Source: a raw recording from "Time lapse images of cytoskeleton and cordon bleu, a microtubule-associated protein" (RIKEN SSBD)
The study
The authors ask how microtubules affect condensate formation and actin assembly by the actin nucleator Cobl (cordon-bleu) at epithelial junctions, using cell recordings and cell-free assays with purified proteins.

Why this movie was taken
It is a control without Cobl or microtubules, one of three actin-alone recordings listed, for comparison with actin plus 100 nM Cobl, with or without taxol-stabilized microtubules. There are no cells. Grey is 1 uM rabbit skeletal muscle actin (20% Alexa Fluor 488-labelled), mixed as monomers into polymerization buffer at room temperature with 0.5% methylcellulose. The glass is coated with inactivated (NEM) myosin to tether filaments. TIRF shows only a thin layer near the glass. Single panel, 0.16 um per pixel, field 82 um; 91 frames, 10 s apart, 0 to 15 min. Time zero is the first frame; the delay from mixing is unknown. The images are lightly smoothed with one fixed contrast (gamma 0.85), without bleach or drift correction. Brightness cannot be compared between movies.

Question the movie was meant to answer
How does actin behave near the glass over 15 min without Cobl or microtubules, and how do its amount and arrangement change, if at all?

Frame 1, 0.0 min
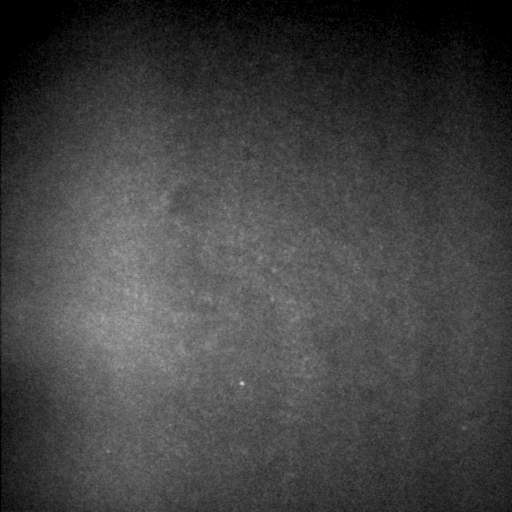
The system is purified muscle actin, with no cells, left to assemble on its own. ATP-actin monomers join end to end into two-stranded filaments, but the first dimers and trimers are unstable, so spontaneous nucleation is slow. Once a nucleus forms, elongation is much easier. At 1 uM, well above the barbed-end critical concentration of about 0.1 uM known from other work, barbed ends should add roughly ten subunits a second, or 1 to 2 um of filament a minute. Methylcellulose crowds filaments toward the glass, and NEM-myosin, which binds actin but cannot walk, holds them in the TIRF layer. With Cobl absent, the recording probes how much filament actin produces by itself, the baseline for judging nucleation by Cobl and any effect of microtubules.

At this moment actin shows no resolvable filaments. Its label forms a diffuse haze, as expected if most is still monomeric and freely diffusing, though very short oligomers would look the same; the haze's broad unevenness probably reflects illumination. The one bright, compact spot and a few fainter ones could be short filaments or seeds, but aggregates are equally plausible until they elongate. Actin is therefore probably still in its nucleation lag, or only just leaving it.

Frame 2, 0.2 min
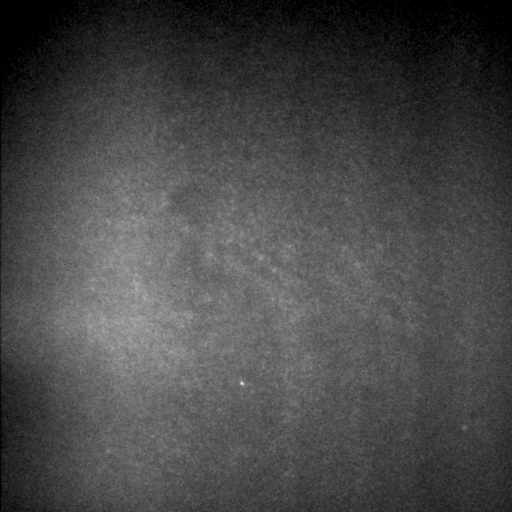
Actin shows no visible assembly over these 10 seconds and remains a diffuse haze without resolvable filaments. The haze does brighten by about a tenth, but the compact particle brightens with it, so the illumination or focus is probably settling rather than polymer forming. Much of the haze's faint mottling keeps its place, which suggests label or texture fixed at the glass; the part that changes is what molecules diffusing through the TIRF layer plus camera noise would give. Neither is evidence of new nuclei.

The compact bright particle and several fainter ones stay in place, so they are attached to the glass, perhaps through NEM-myosin, rather than drifting in solution. None has sprouted a filament. That does not yet rule them out as seeds: at the rate expected for 1 uM actin, a barbed end would add only about 0.3 um in this time, close to the optical resolution limit. Particles that stay compact over the next minute or two would more likely be aggregates or capped, non-growing actin. The interval is compatible with the nucleation lag but too short to confirm it.

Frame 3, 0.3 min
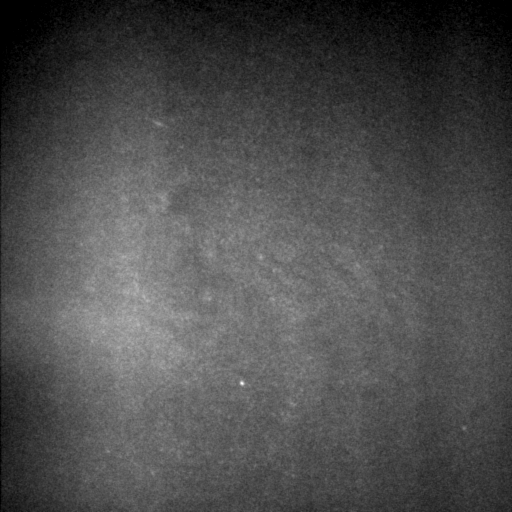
Actin may now be showing its first filament: a faint, short, straight streak, roughly 2 um long, has appeared near the glass away from the bright particle, where nothing was visible 10 seconds earlier. At the expected elongation rate, a barbed end adds only about 0.3 um in that time, so this object probably did not grow there from a new nucleus. More likely, a filament already assembled in solution came down into the TIRF layer, helped by methylcellulose crowding and perhaps caught by NEM-myosin. Two um is about 740 subunits, over a minute of growth, which would place its nucleation before the recording began. If so, the lag was already ending for at least a few filaments. A passing aggregate blurred by motion remains possible; staying put and lengthening would favour a tethered filament.

Elsewhere, actin remains a diffuse haze, and the compact particle still has no visible extension, so widespread assembly is not yet evident.

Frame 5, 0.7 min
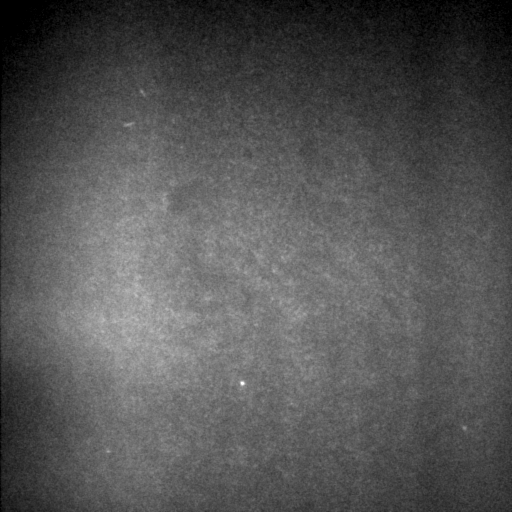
Actin now has two short, straight filament candidates near the glass, so a little polymer is present, but assembly is still sparse. The first streak did not keep its place: by 0.5 min a streak of similar length, about 2 um, lies some 5 um away at a different angle, then barely moves over the next 10 seconds. Either the same filament slid and turned along the glass before being caught, or it left the TIRF layer and another landed. So NEM-myosin probably was not holding the one seen at 0.3 min.

The second, about 1 um long, appears at 0.5 min and by 0.7 min has turned while staying in place, as a filament held at a single point by NEM-myosin would pivot.

Neither has clearly lengthened, but the 0.3 um or so expected in 10 seconds is near the resolution limit. The bright particle remains compact, making an aggregate or non-growing actin somewhat more likely. The surrounding haze has brightened by about a tenth since 0.3 min, but the fixed particles brighten too, so the optics settling explains this better than actin assembly.

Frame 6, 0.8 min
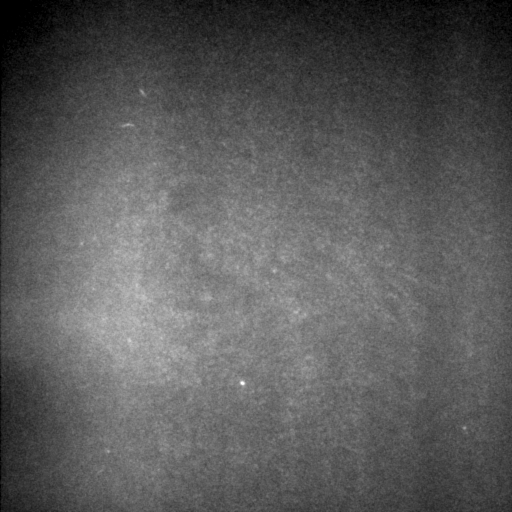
Actin's longer filament candidate now behaves like a real, flexible filament held near the glass. It stays in the same place but changes from a straight rod to a shallow arc, which a rigid aggregate would not do. Thermal bending can explain this: in other work actin's persistence length is about 10 um, so a filament of 2 to 3 um should visibly flex when only part of it is held, probably here by NEM-myosin.

It also looks longer, about 2.5 um against just under 2 um. Barbed-end growth would supply only about 0.3 um in 10 seconds, so some of the gain may be a faint end settling into the TIRF layer, or measurement error. The shorter filament keeps its position and roughly its angle.

Elsewhere, actin shows a few faint specks and short streaks within the haze. They could be small filaments touching down, but are barely above the flicker. The bright particle still has no extension, so polymer near the glass remains sparse.

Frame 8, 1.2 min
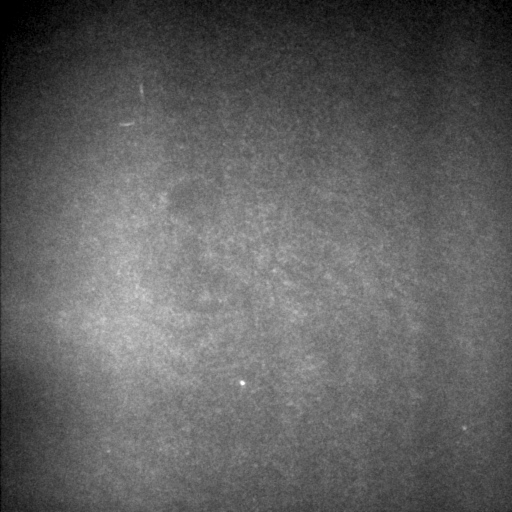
Actin's two filaments stay anchored near the glass while their free parts keep bending and swinging. The longer one reverses its shallow curve, from arched one way to bowed the other, with its position and length of about 2.5 um nearly unchanged. That reversal fits thermal bending of a partly held filament better than a fixed bend, and gives no clear sign of growth.

The shorter filament rotates over the last 10 seconds and now looks just over 2 um long, up from about 1.5 um. Barbed-end addition could supply 0.3 to 0.7 um over 20 seconds, so this may be elongation, but a tilted end settling into the TIRF layer could do the same.

Actin elsewhere remains haze: most faint specks noted at 0.8 min fade or flicker, so they were not clearly new filaments. The bright particle has produced no extension in over a minute, when a free barbed end should have added 1 to 2 um, so it is probably an aggregate or capped actin.

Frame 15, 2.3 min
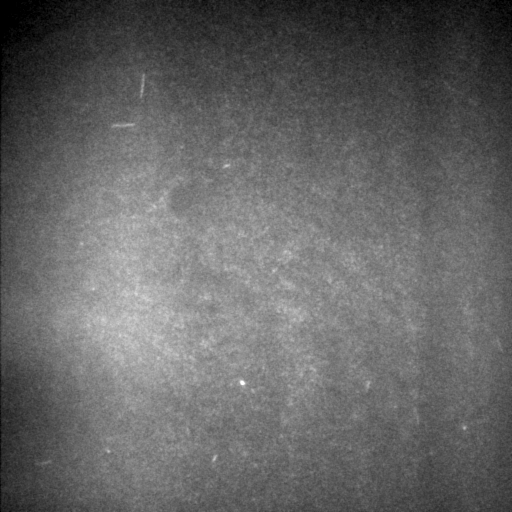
Actin is now clearly elongating. Over 70 seconds, the first filament lengthens from about 2.5 to 3.7 um and the second from about 2.3 to 3.9 um. That is roughly 1.0 to 1.4 um a minute, or 6 to 9 subunits a second, close to the rate expected for a free barbed end in 1 uM actin. In both, one end barely moves while the other advances, so the advancing end is probably the barbed one; the pointed end grows far more slowly in other work (PMC4375888). Sustained lengthening makes growth likelier than a tilted end settling into view. The first filament still bends and straightens as it grows, so it remains only partly held.

Actin polymer near the glass is also becoming more numerous: from about 1.5 min, several short filaments of roughly 1 to 2.5 um appear one after another in separate places. Their length on arrival suggests they nucleated earlier in solution and then landed. The bright particle still grows nothing, supporting an aggregate or capped actin.

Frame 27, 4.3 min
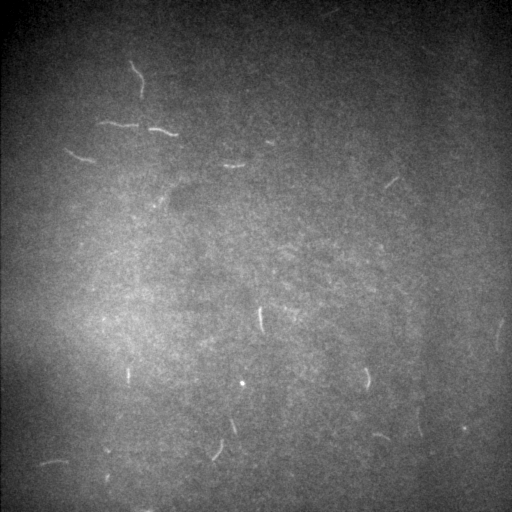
Actin is both elongating steadily and gaining filaments at the glass. Over two minutes the first two filaments lengthen from just under 4 to about 6.6 um, and a third from about 1 to 3.6 um. All three add some 1.2 to 1.5 um a minute, or 8 to 9 subunits a second, the same pace as before, so the free-monomer pool is probably barely depleted. In the first two, most of the growth is again at one end, probably the barbed end.

Visible filaments roughly double, from about eight to about seventeen. Two arrive already 3.5 to 4 um long within 20 seconds, over two minutes' worth of growth, so they almost certainly assembled in solution and then landed. New filaments here therefore measure capture as well as nucleation.

The filaments bend as they lengthen, one passing from straight to arched to S-shaped, consistent with thermal bending between sparse tethers. They stay separate, without obvious bundles or branches, and the bright particle still grows nothing.

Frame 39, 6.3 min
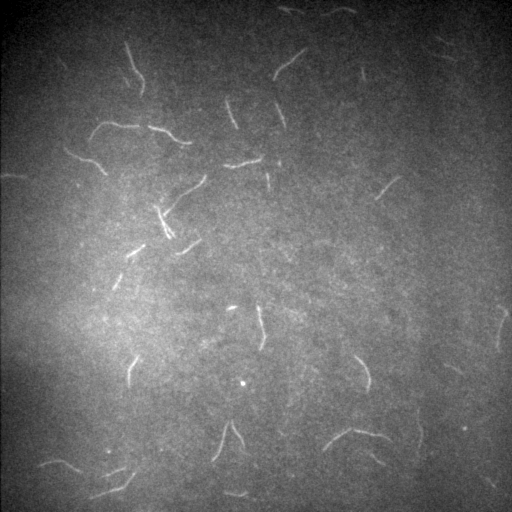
Actin keeps elongating at an undiminished pace while filaments accumulate faster at the glass. Four tracked filaments each gain about 3 µm in two minutes, two of them passing 9 µm. That is roughly 1.5 µm a minute, or 9 subunits a second, so monomer is probably still not limiting. Growth is mainly at one end while the other stays put, as expected for barbed-end addition.

Visible filaments roughly double again, to nearly forty. Several of the latest appear within 20 seconds already 5 to 9 µm long. At this growth rate the longest needed about six minutes, so it probably nucleated near the start of the recording and has only now been captured. The burst therefore does not mean nucleation suddenly sped up.

Actin filaments now begin to meet and cross. The V-shaped pairs include filaments that were separate at 4.3 min, and no branching protein is present, so these are chance contacts. One new cluster has two nearly parallel filaments, but whether they are bundled or just overlapping is unclear.

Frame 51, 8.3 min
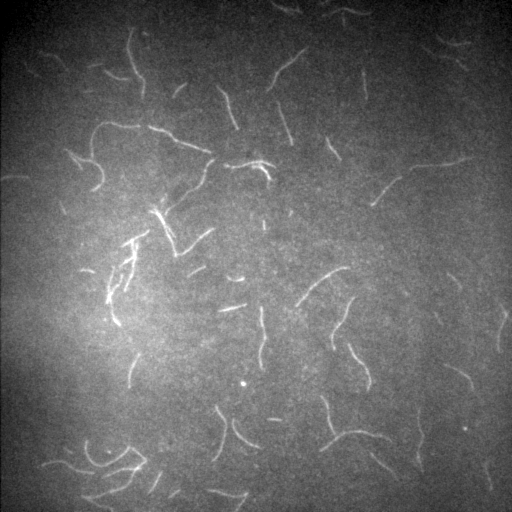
Actin keeps elongating at nearly the same rate while more filaments collect at the glass. Several tracked filaments each gain about 3 µm in two minutes, mostly at one end, or 9 to 10 subunits a second, so free monomer is probably still not limiting. Growth is uneven, though: one bent filament near the lower-left cluster barely lengthens. Its barbed end may be blocked, or may lie above the TIRF layer.

Visible filaments rise from nearly forty to about sixty. Several again appear already 5 to 9 µm long, so capture of filaments made in solution still inflates the count; the smaller new ones could be recent nuclei or partial landings.

Actin contacts now multiply as new filaments land beside old ones and growing ends extend into neighbours. By 8.3 min one cluster forms a ladder of crossing and closely aligned filaments. Methylcellulose crowding could favour such side-by-side contact, but most filaments remain separate and randomly oriented, and stable bundling is not established.

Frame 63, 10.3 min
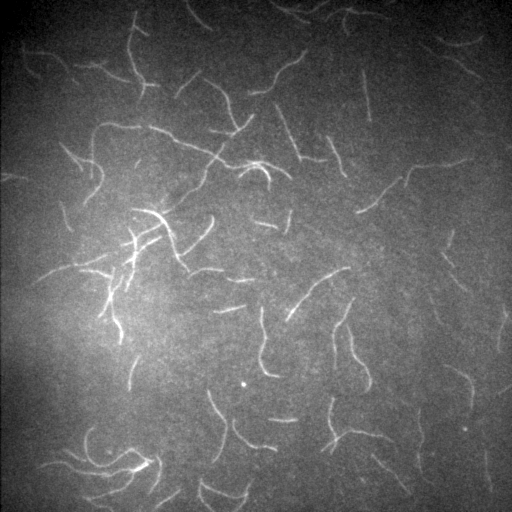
Actin polymer near the glass now grows more by elongation than by new arrivals. Most of about ten measured filaments add 2.5 to 3.5 µm in two minutes, or 8 to 10 subunits a second, so monomer is still not visibly limiting. Exceptions persist: the short filament below the ladder-like cluster gains almost nothing, suggesting a blocked barbed end. The count rises only modestly, to perhaps seventy, although a stretch over 10 µm long appearing beside the ladder within about 20 seconds shows that capture continues.

Actin contacts increasingly become alignments, but these are not firmly zipped. In the bright cluster above the ladder, two strands lie together along their upper part, and the free end of the shorter one closes onto its neighbour around 9.5 to 9.8 min; by 10.0 min it has splayed off again and remains a short spur at 10.3 min. So the strands are in close contact along part of their length, while the free end still fluctuates. Weak attraction through methylcellulose crowding is one explanation, since in other work methylcellulose above about 0.2% bundles actin (PMC2443286) and this buffer has 0.5%; simple overlap held by NEM-myosin is another. Elsewhere growing ends run across neighbours; one crossing filament now looks continuous with a recently landed one, but overlap is as likely as annealing.

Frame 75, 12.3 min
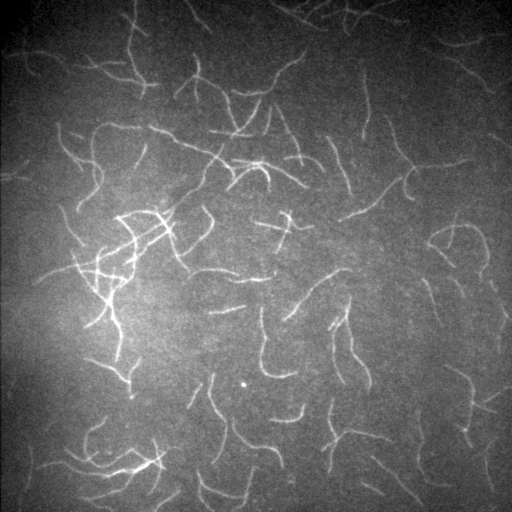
Actin's two sources of visible polymer, elongation and capture, both continue, now weaving the filaments into a looser, more connected mesh. Several filaments with clear ends each add about 2.7 to 3.3 µm in two minutes, still 8 to 10 subunits a second, so free monomer remains plentiful. A few stall: the short filament below the ladder and the long oblique one near the centre gain almost nothing, as expected if their barbed ends are blocked, although an end lifted above the TIRF layer would look the same.

Capture picks up again, bringing the count to perhaps eighty-five. A curved stretch of about 17 µm settles into view around 12 min, within about 30 seconds; if it is one filament, it is probably about as old as the recording.

In the ladder, growing and newly landed filaments close gaps, and two ends meet at a sharp corner by 11.7 min. These contacts look like overlap rather than branching, with end-to-end annealing possible where strands line up. Most filaments stay single, so bundling remains local.

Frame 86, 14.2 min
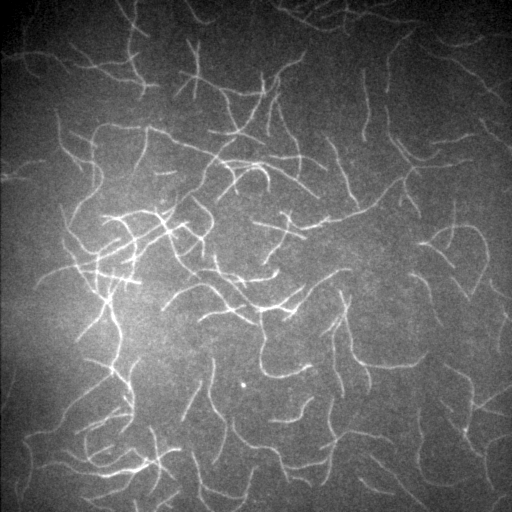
Actin is now knitting its central filaments together mainly by capture, while elongation continues at nearly the same pace. Most clear ends still add roughly 1.0 to 1.6 µm a minute, so monomer is still not visibly limiting. The oblique central filament again gains nothing, strengthening the case for a blocked end. A second filament, toward one edge of the field, grew at about 1.6 µm a minute until about 12.3 min and has gained almost nothing since; an abrupt stop after steady growth fits a barbed end becoming blocked, though an end that lifted away would look similar.

One filament shows capture in stages: a piece of about 3 µm touches down near the centre at 13.3 min, and by 14.2 min about 18 µm is visible. That is over ten times faster than growth, so a long filament is probably settling progressively into the TIRF layer. Other stretches over 10 µm land within about 20 seconds, bringing the count to perhaps a hundred.

Two ends that faced each other across a gap of about 4 µm are brought within about 1 µm at 13.0 min, when a bright stretch lands along one of them within 10 seconds. The ends come side by side near 13.8 min and form a thicker, forked overlap by 14.2 min, which favours side-by-side alignment over annealing. Without Cobl or microtubules, actin remains mostly single, randomly oriented filaments.

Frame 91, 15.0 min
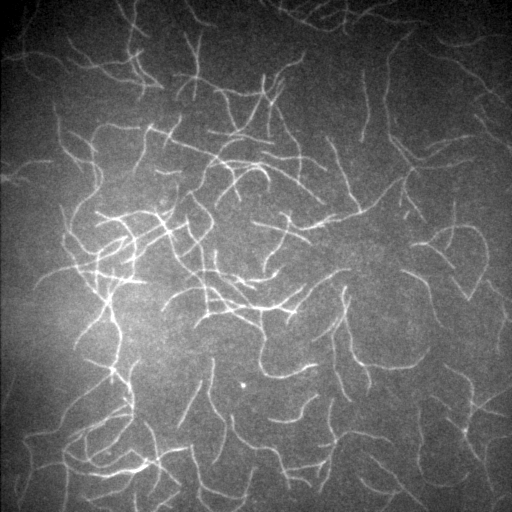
Actin ends the recording still assembling and still being captured, with no sign of a plateau. Clear filament ends gain about 0.6 to 1.4 µm in these 50 seconds, typically about 1 µm, or near 7 subunits a second. That may be slightly slower than before, as a gradual fall in free monomer would produce, but 50 seconds is too short to establish a change; monomer is probably still well above the critical concentration.

Capture again makes the largest changes. Near the centre, one filament gains about 9 µm of visible length within roughly 20 seconds and crosses to a lower cluster, far too fast for growth, so an existing free end probably settled into the TIRF layer. A separate stretch of about 5 to 6 µm lands across a neighbour in the last 10 seconds. In another region, two facing ends close a gap of 2 to 3 µm within about 20 seconds; overlap and annealing cannot be told apart.

The bright particle never grew a filament, so it was probably not a seed. Without Cobl or microtubules, actin forms a slowly filling, loose mesh of mostly single filaments, with only local alignment and no persistent focus of assembly.

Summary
Purified actin assembles by itself in two steps: rare nucleation, then easy elongation, mainly at barbed ends. At 0 min it is an unresolved haze, probably mostly monomer. The first filament candidates, 1 to 2 µm long, appear between 0.3 and 0.7 min, and sustained growth is clear by 2.3 min. Most tracked filaments then add about 1.1 to 1.6 µm a minute, or 7 to 10 subunits a second, usually at one end, through 15 min. Other work with NEM-myosin tethers at 1 µM actin found about 9 (PMC4375888). Visible filaments rise from two at 0.7 min to about seventeen at 4.3, seventy at 10.3 and a hundred at 15 min. Many arrive already several µm long, so capture adds to nucleation and growth; methylcellulose crowding and NEM-myosin tethers probably cause it. Partly held filaments bend thermally, and from about 6 min they increasingly meet and cross. Some lie side by side, though free ends can part again. By 15 min actin is a loose, locally dense mesh, still gaining polymer.

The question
Without Cobl or microtubules, actin near the glass goes from haze (0.0 min) to sparse short filaments (0.7 and 4.3 min), then longer, crossing ones (10.3 min) and a loose mesh (15.0 min). Filaments increase in number and length without a plateau. They stay mostly single and randomly oriented, with local thick stretches but no condensate-like focus that produces filaments. The movie answers clearly for arrangement and single-filament growth, but only partly for amount: TIRF misses polymer in solution, landing inflates counts, the mixing delay is unknown, and the haze brightens by half in the first minute together with fixed particles, so total brightness does not report assembly. It sets a baseline but cannot show what Cobl or microtubules change.

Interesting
1. Elongation barely slows over 15 min. Typical ends add 1.4 to 1.6 µm a minute from 4 to 10 min, about 1.3 to 1.4 from 10 to 14, and perhaps 1.1 in the last minute. One filament below the centre grows from about 4 µm (4.3 min) to 13 (10.3) and 19.5 (15.0). Free monomer may be little depleted because nuclei are few. Confidence: high for sustained growth, low for the late slowing, moderate for the cause. Test: measure bulk polymer with pyrene-actin in the same buffer, or extend recording to a plateau.

2. A few filaments stall while neighbours grow: a short one after about 6 min, the oblique central one after about 10.5, and another, which had been growing at 1.6 µm a minute, after about 12.3. Trace capping protein, damaged ends or surface attachment could block barbed ends; an end above the TIRF layer could mimic this. Occasional barbed-end pauses occur in other TIRF work (PMC4375888). Confidence: moderate to high that stalling is real, low for its cause. Test: use gel-filtered actin, vary NEM-myosin density, and image deeper.

3. Strands lie together as thicker stretches without an added crosslinker. Above the ladder, one free end closes onto its neighbour around 9.5 to 9.8 min but splays off again by 10.0; near the centre, two ends meet near 13.8 min and overlap by 14.2. Methylcellulose above about 0.2% bundles actin in other work (PMC2443286), and 0.5% is used here, perhaps aided by NEM-myosin. This matters when judging bundling with Cobl. Confidence: moderate for close contact, low for true bundling, since overlap can look similar. Test: vary each component and use two-colour filaments.

